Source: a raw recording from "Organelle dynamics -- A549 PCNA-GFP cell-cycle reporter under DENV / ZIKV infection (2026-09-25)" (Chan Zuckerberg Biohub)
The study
Live A549 human lung adenocarcinoma cells, endogenously tagged with PCNA-GFP, were left uninfected or infected with Dengue or Zika virus at MOI 5 (70,000 cells seeded per well) and imaged in 3D on the mantis correlative label-free and light-sheet microscope. PCNA marks DNA replication foci and serves as a cell-cycle (S-phase) reporter.

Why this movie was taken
It is one of 33 fields of the uninfected control well C2, for comparison with Dengue (C3) and Zika (C4) wells. It was not chosen for what it shows and may be uneventful. Left panel: PCNA fluorescence (white), an archive projection that may not span the whole cell depth, reduced in size, gamma 0.55, fixed contrast; the brightest parts can saturate. Right panel: label-free phase of the same field, one plane. 91 frames, 30 min apart, from 3 to 48 h after the other wells were infected; 0.227 µm per pixel. No virus was added here, and no channel reports infection. Bleaching, drift and focus are uncorrected. Fields of one well can overlap, so they are not independent replicates.

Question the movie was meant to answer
How do PCNA signal, cell cycle and cell appearance behave over about two days without infection, as a baseline for the infected wells?

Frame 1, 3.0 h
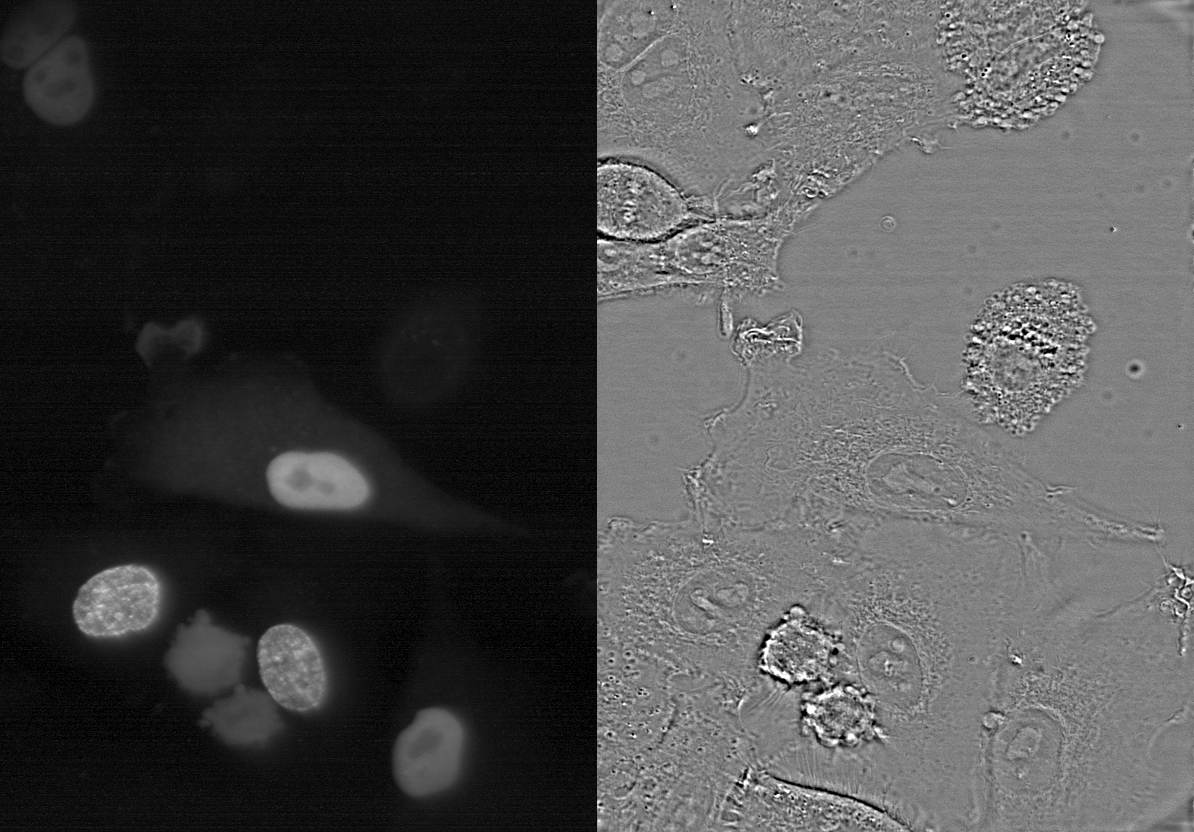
These A549 cells carry GFP on their own PCNA, the ring-shaped clamp that holds DNA polymerases on the template. In other work, free PCNA fills the nucleoplasm but not the nucleoli in G1 and G2, gathers at replication sites in S phase, and spreads through the cell when the nuclear envelope breaks down at mitosis. With no virus added, this well asks how often cells replicate, divide or die on their own over two days.

The culture is subconfluent and unsynchronised: an upper and a lower sheet face each other across a gap covering roughly a quarter of the field, and only a few cells have bright PCNA. Two neighbouring flat cells are replicating DNA: their PCNA is gathered into many fine foci across the nucleus, probably early to mid S. The elongated cell above them and another beside them keep PCNA diffuse around dark nucleoli, so they are in G1 or G2; one frame cannot say which. Two adjoining nuclei at the edge of the upper cell sheet are dimmer and also diffuse, perhaps G1 sisters.

Between the two S-phase cells, a pair of small, blebbing cells has PCNA throughout the cell body with no distinct nucleus. They could be daughters finishing division or dying cells; respreading would settle it. In the upper sheet a cell without detectable PCNA is rounded, probably in mitosis. Two granular, poorly spread cells show little or no PCNA, suggesting quiescence, poor health or low expression of the tag.

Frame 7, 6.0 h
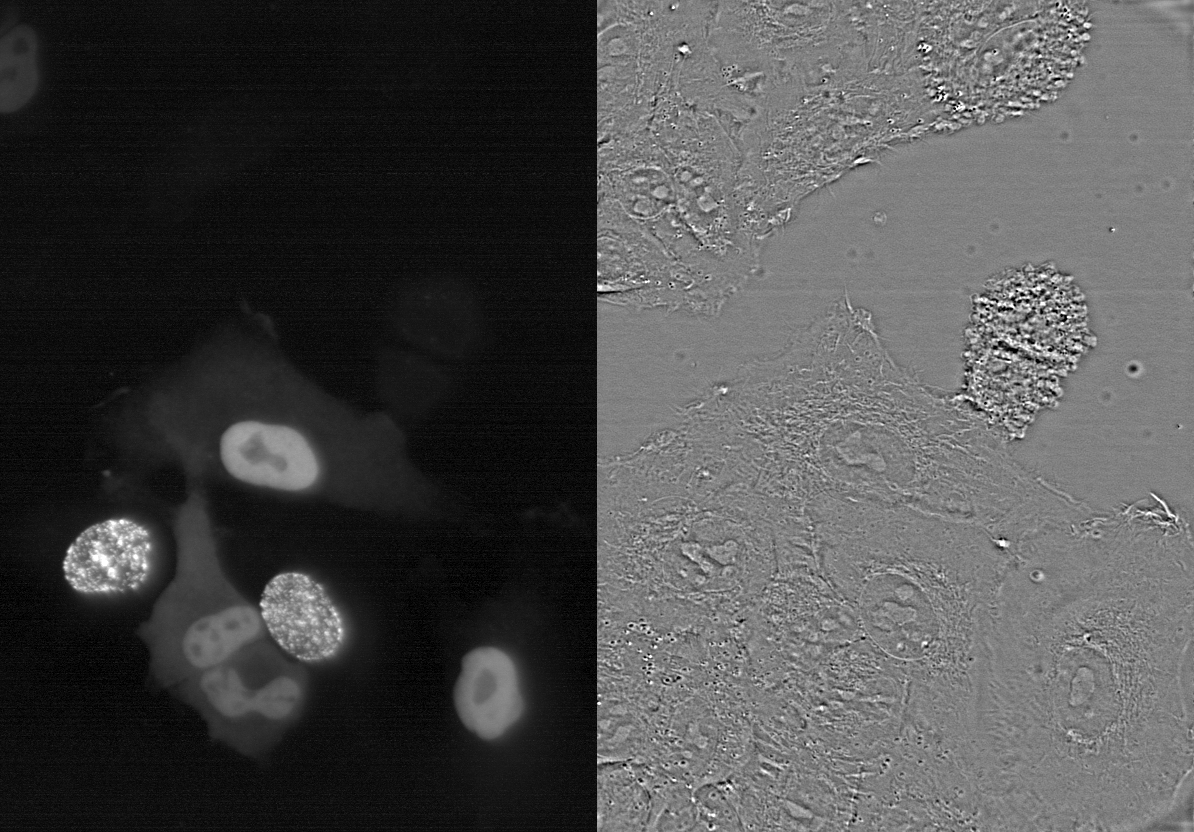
The small blebbing pair were daughters finishing division, not dying cells. Within half an hour they flattened and rebuilt nuclei, and PCNA then became clearer in each nucleoplasm around dark nucleoli, as expected when nuclear import resumes in early G1. Considerable PCNA remains in their cytoplasm, and the lower daughter's nucleus is bent and lobed, perhaps from uneven nuclear reassembly.

Both S-phase neighbours are still replicating. The left one's PCNA has gathered into larger, brighter clusters, most clearly by the last frame, which suggests progress toward mid or late S as clustered, later-firing domains replicate; the right one keeps finer, sharper foci and seems to lag.

The isolated granular cell was cycling, so my suggestion of quiescence or poor health was wrong for it. It rounded at 5.0–5.5 h and by 6.0 h had respread as two cells with a boundary between them. Its dim PCNA therefore probably reflects low tag expression. The rounded upper-sheet cell likewise flattens by 4.0 h beside new nuclei with nucleoli, so it too probably divided. PCNA brightness alone cannot identify cycling cells here.

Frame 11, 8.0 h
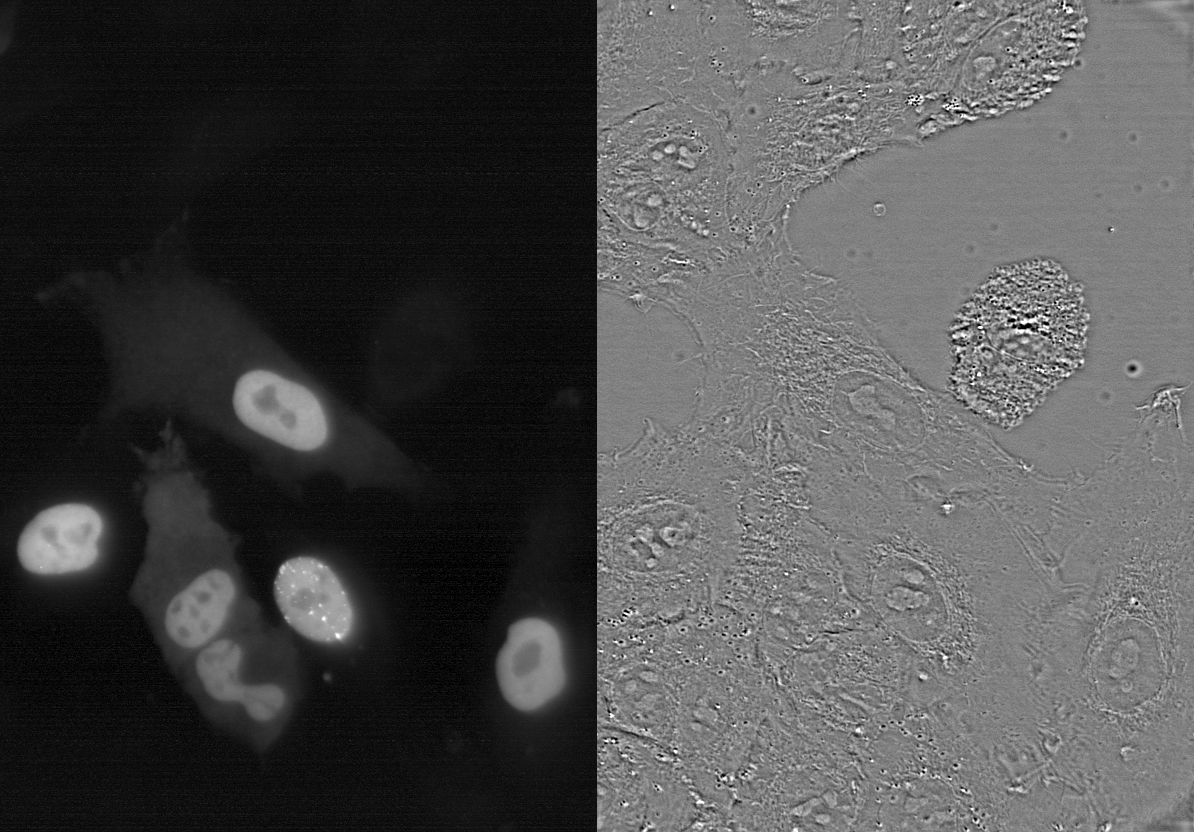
The two S-phase neighbours finish, or nearly finish, replicating. In both, PCNA first gathers into fewer, larger foci on a darker nucleoplasm, then between 7.5 and 8.0 h most of it is released. The left nucleus becomes uniform around dark nucleoli, consistent with entry into G2; the right one keeps scattered small spots, probably the last replication sites, so it still lags. As DNA synthesis ends, PCNA is unloaded and refills the nucleoplasm, so the lost foci mean redistribution, not lost protein. Their near-synchrony suggests they may be sisters, though their earlier division was not seen.

The daughter pair stays diffuse, as expected for G1, and the lower nucleus remains lobed, so its shape was not a brief reassembly stage. The elongated diffuse cell extends protrusions and bridges to the upper sheet without changing its PCNA pattern.

The two products of the granular cell's division stay pressed together and share one granular outline, but a fine line still runs between them, with a nucleolus-bearing nucleus emerging on each side. Cytokinesis therefore most likely completed, and the daughters simply have not moved apart.

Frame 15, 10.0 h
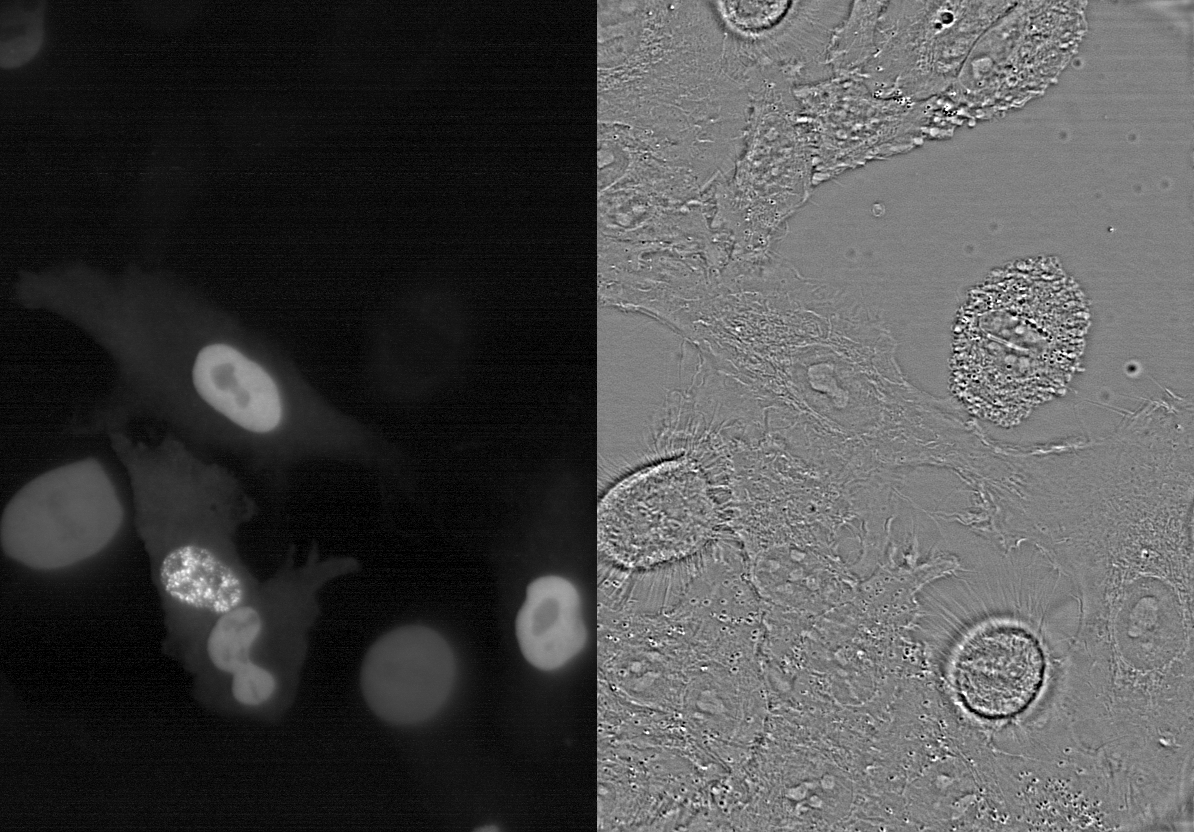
The two former S-phase neighbours enter mitosis almost together. The right cell's last replication foci fade by 9.0 h and both nuclei are then uniform, so G2 seems to have lasted only about 1–2 h. Between 9.5 and 10.0 h both cells round up, trailing retraction fibres, and PCNA fills each cell body without a nuclear outline, as expected after nuclear envelope breakdown. Their dimmer signal probably reflects dilution of nuclear PCNA into a larger, thicker volume. The right cell is the rounder one, so its lag in replication has closed.

The upper daughter starts replicating: its diffuse PCNA condenses into bright foci within half an hour, about 7 h after division. Its lobed sister remains diffuse, so their G1 lengths differ, and extends a protrusion toward the space freed by the rounding cell.

A dim cell at the sheet edge is furrowed at 9.0 h and respread by 9.5 h, again showing that weakly tagged cells divide.

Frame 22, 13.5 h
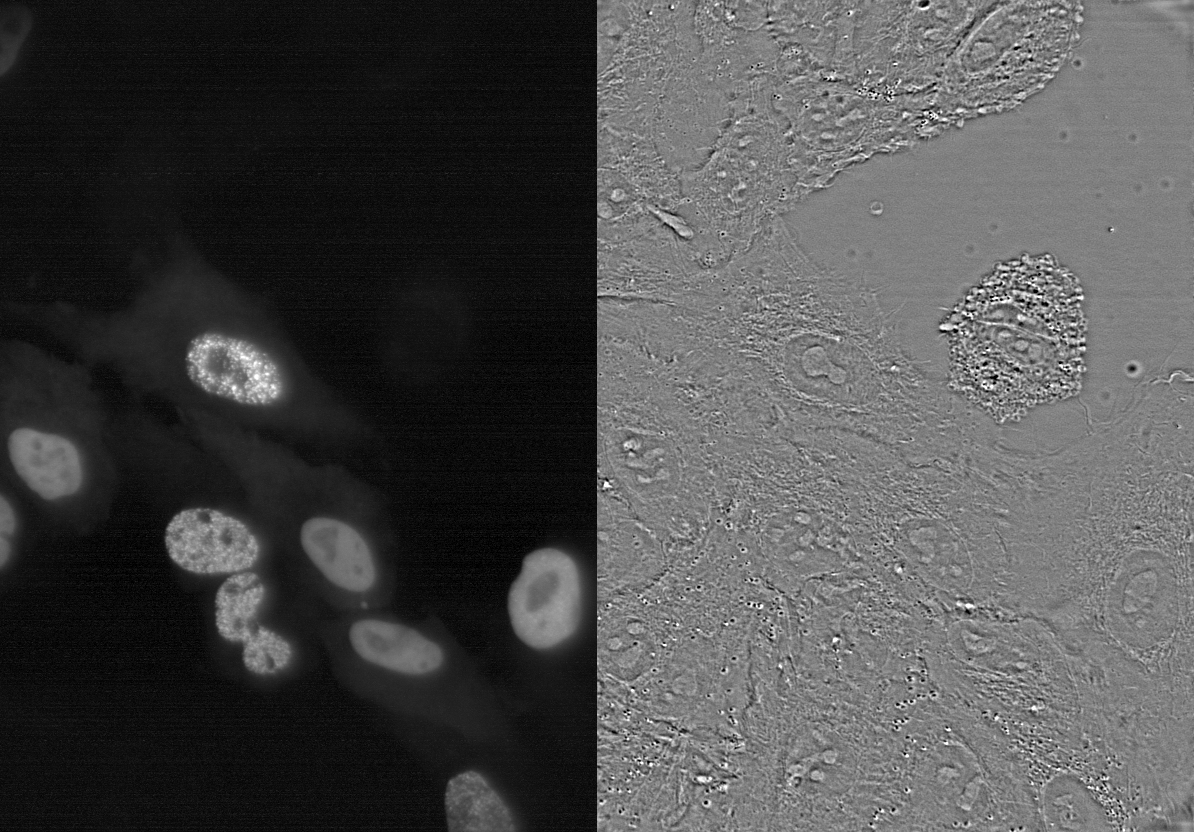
Both mitotic neighbours divide within half an hour, and all the visible daughters then enter G1. By 10.5 h the right cell's daughters have rebuilt nuclei and are respreading while the left cell's are still rounded and joined at a furrow, so the cell that lagged in replication finishes first. PCNA then concentrates in the new nuclei around dark nucleoli, and the right-hand sisters move apart.

Two more cells start S phase. The lobed sister switches from diffuse PCNA to foci between 10.5 and 11.0 h, about an hour after its sibling, so their G1 lengths differ only modestly. Both its lobes switch together, as expected if they share one nucleoplasm or cytoplasm; the odd shape did not block replication. The elongated cell, diffuse through 12.5 h, gains faint foci at 13.0 h and bright ones by 13.5 h. It was therefore most likely in G1, not G2, for at least 9.5 h.

In the upper daughter, coarse foci become finer and more widespread as its nucleus enlarges, probably as more early-firing domains replicate.

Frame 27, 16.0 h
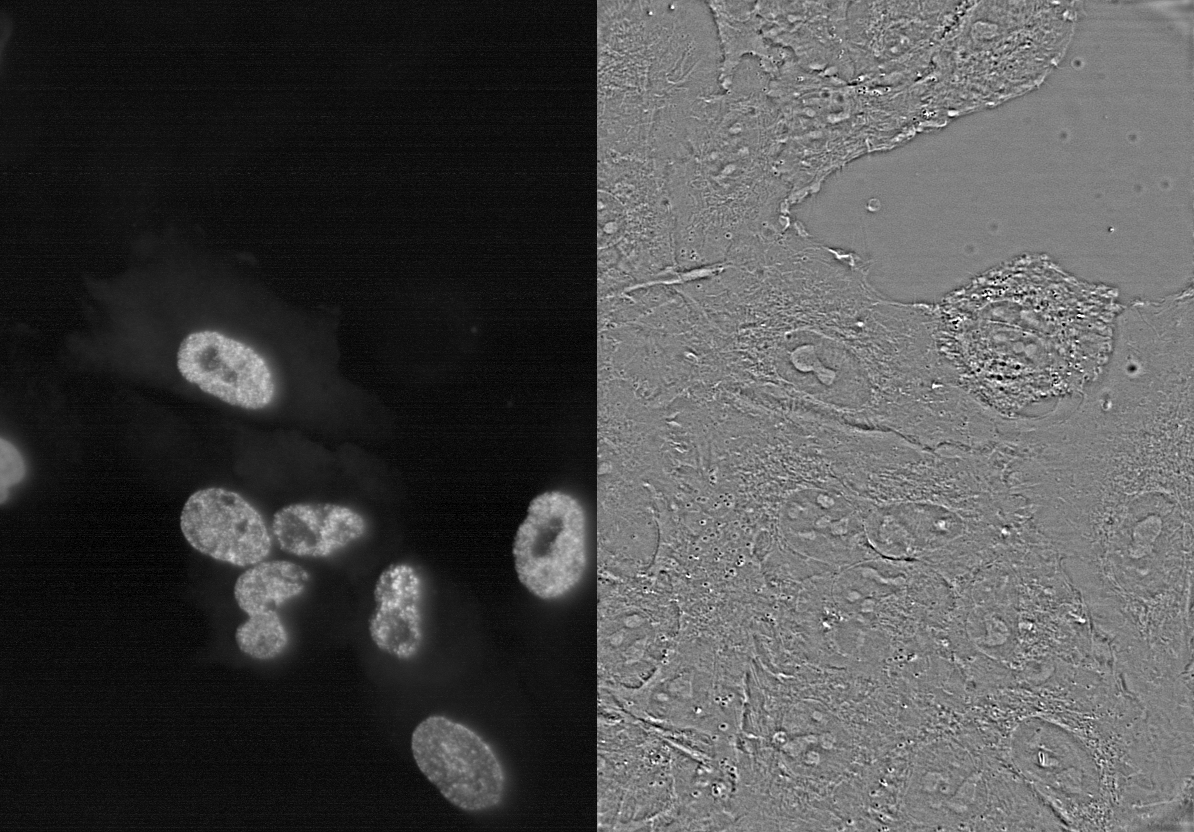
Three more cells start replicating within about two hours, so most bright nuclei here are now in S phase. The right-hand nucleus turns from uniform to packed with foci between 13.5 and 14.0 h. It is the cell that lay diffuse beside the first S-phase pair at 3 h, so it spent at least 10.5 h in G1. Of the two central nuclei, the upper follows by 15.0 h and the lower shows faint foci at 15.5 h and bright ones at 16.0 h. They are the right-hand sisters born near 10.5 h, so their G1 lasted only about 4.5–5 h, shorter than the upper daughter's 7 h. A nucleus migrating out beyond the left edge, a daughter of the left-hand mitosis, remains diffuse, probably still in G1.

S phase again opens with coarse, bright foci: the right-hand and elongated cells' foci become finer and more even within about two hours, as the upper daughter's did. This probably reflects more origins firing and PCNA spreading over many small sites. The upper daughter and its lobed sister are still replicating.

A barely labelled cell in the upper sheet rounds at 14.5 h, blebs, and flattens by 15.5 h, probably dividing. Neighbours spread up to the granular cells, narrowing the gap.

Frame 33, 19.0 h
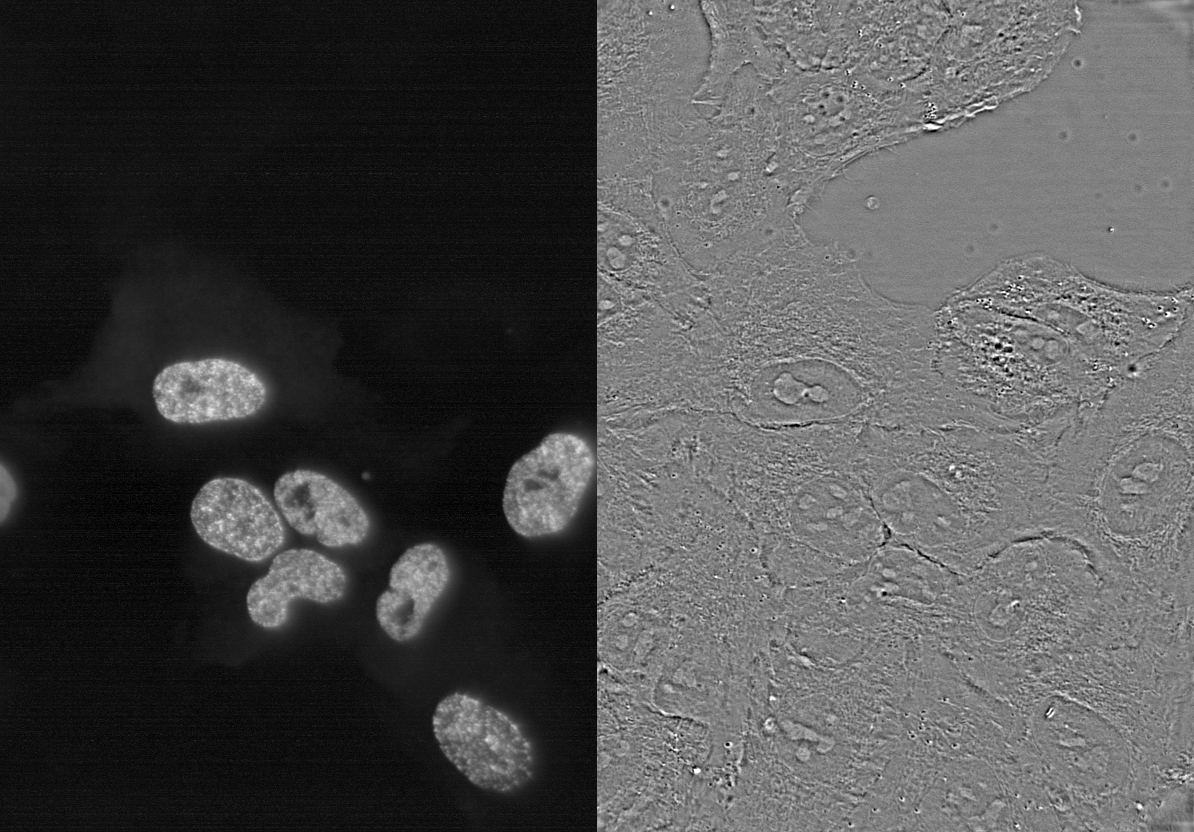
The bright nuclei move through successive stages of the replication programme, and no bright cell divides. The two central nuclei, latest to enter S, lose their coarse opening foci and become finely, evenly speckled by about 18 h. The right-hand nucleus remains finely speckled, so the coarse-to-fine sequence repeats.

Two cells are further on. In the oval nucleus above the lobed one, which is the upper daughter, and in the lowest nucleus, PCNA first marks a thin rim at the nuclear edge, then gathers by 18.5–19.0 h into brighter, separate foci on a darker nucleoplasm. In other cells, peripheral heterochromatin replicates in mid S, so the clamps probably follow the polymerases there once early domains finish. The elongated cell's foci also begin to sharpen, while the lobed nucleus stays fine-grained, apparently lagging behind its sister.

The left-edge nucleus remains diffuse. The granular pair flattens and extends along the gap, so the cells are still motile; as they thin, a line between two nuclei shows more clearly that they are two cells.

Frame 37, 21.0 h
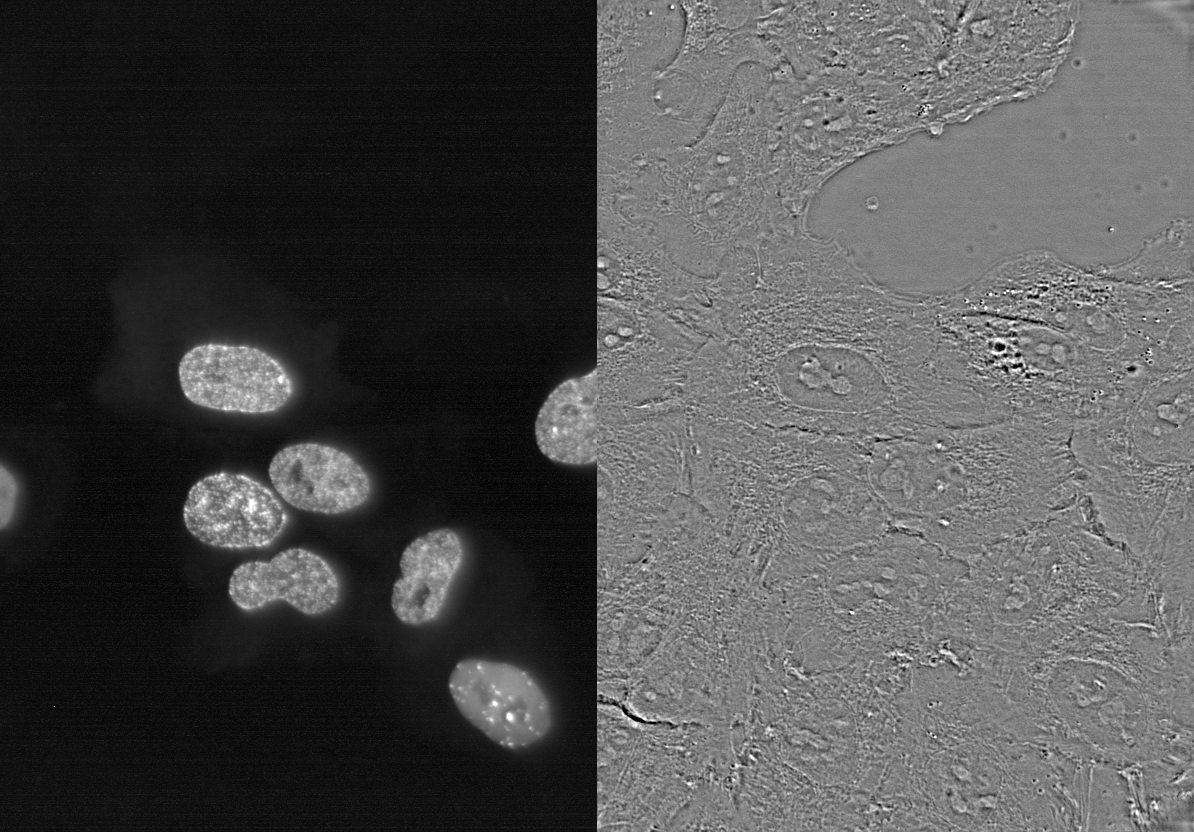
The lowest nucleus reaches the end of replication first. From 19.5 to 20.5 h its PCNA collects into fewer, brighter foci, many at the nuclear edge, on a darkening nucleoplasm. Within the next half hour most is released, leaving an even nucleoplasm with small peripheral spots and a few large foci, probably the last heterochromatin being copied. This repeats the earlier S-phase pair: late clusters build gradually, then many clamps unload almost together, so the cell is nearing G2.

The oval nucleus, the upper daughter, follows, its rim and inner foci brightening into clusters by 21.0 h; its S phase has already lasted about 11 h. The lobed nucleus and the elongated cell both gain sharper peripheral foci by 21.0 h, suggesting mid S, although the lobed one started about two hours earlier; their replication rates apparently differ. The two nuclei beside them stay finely speckled.

The two granular sisters stay side by side, each with its own nucleus and nucleoli and with a dark cell border between them.

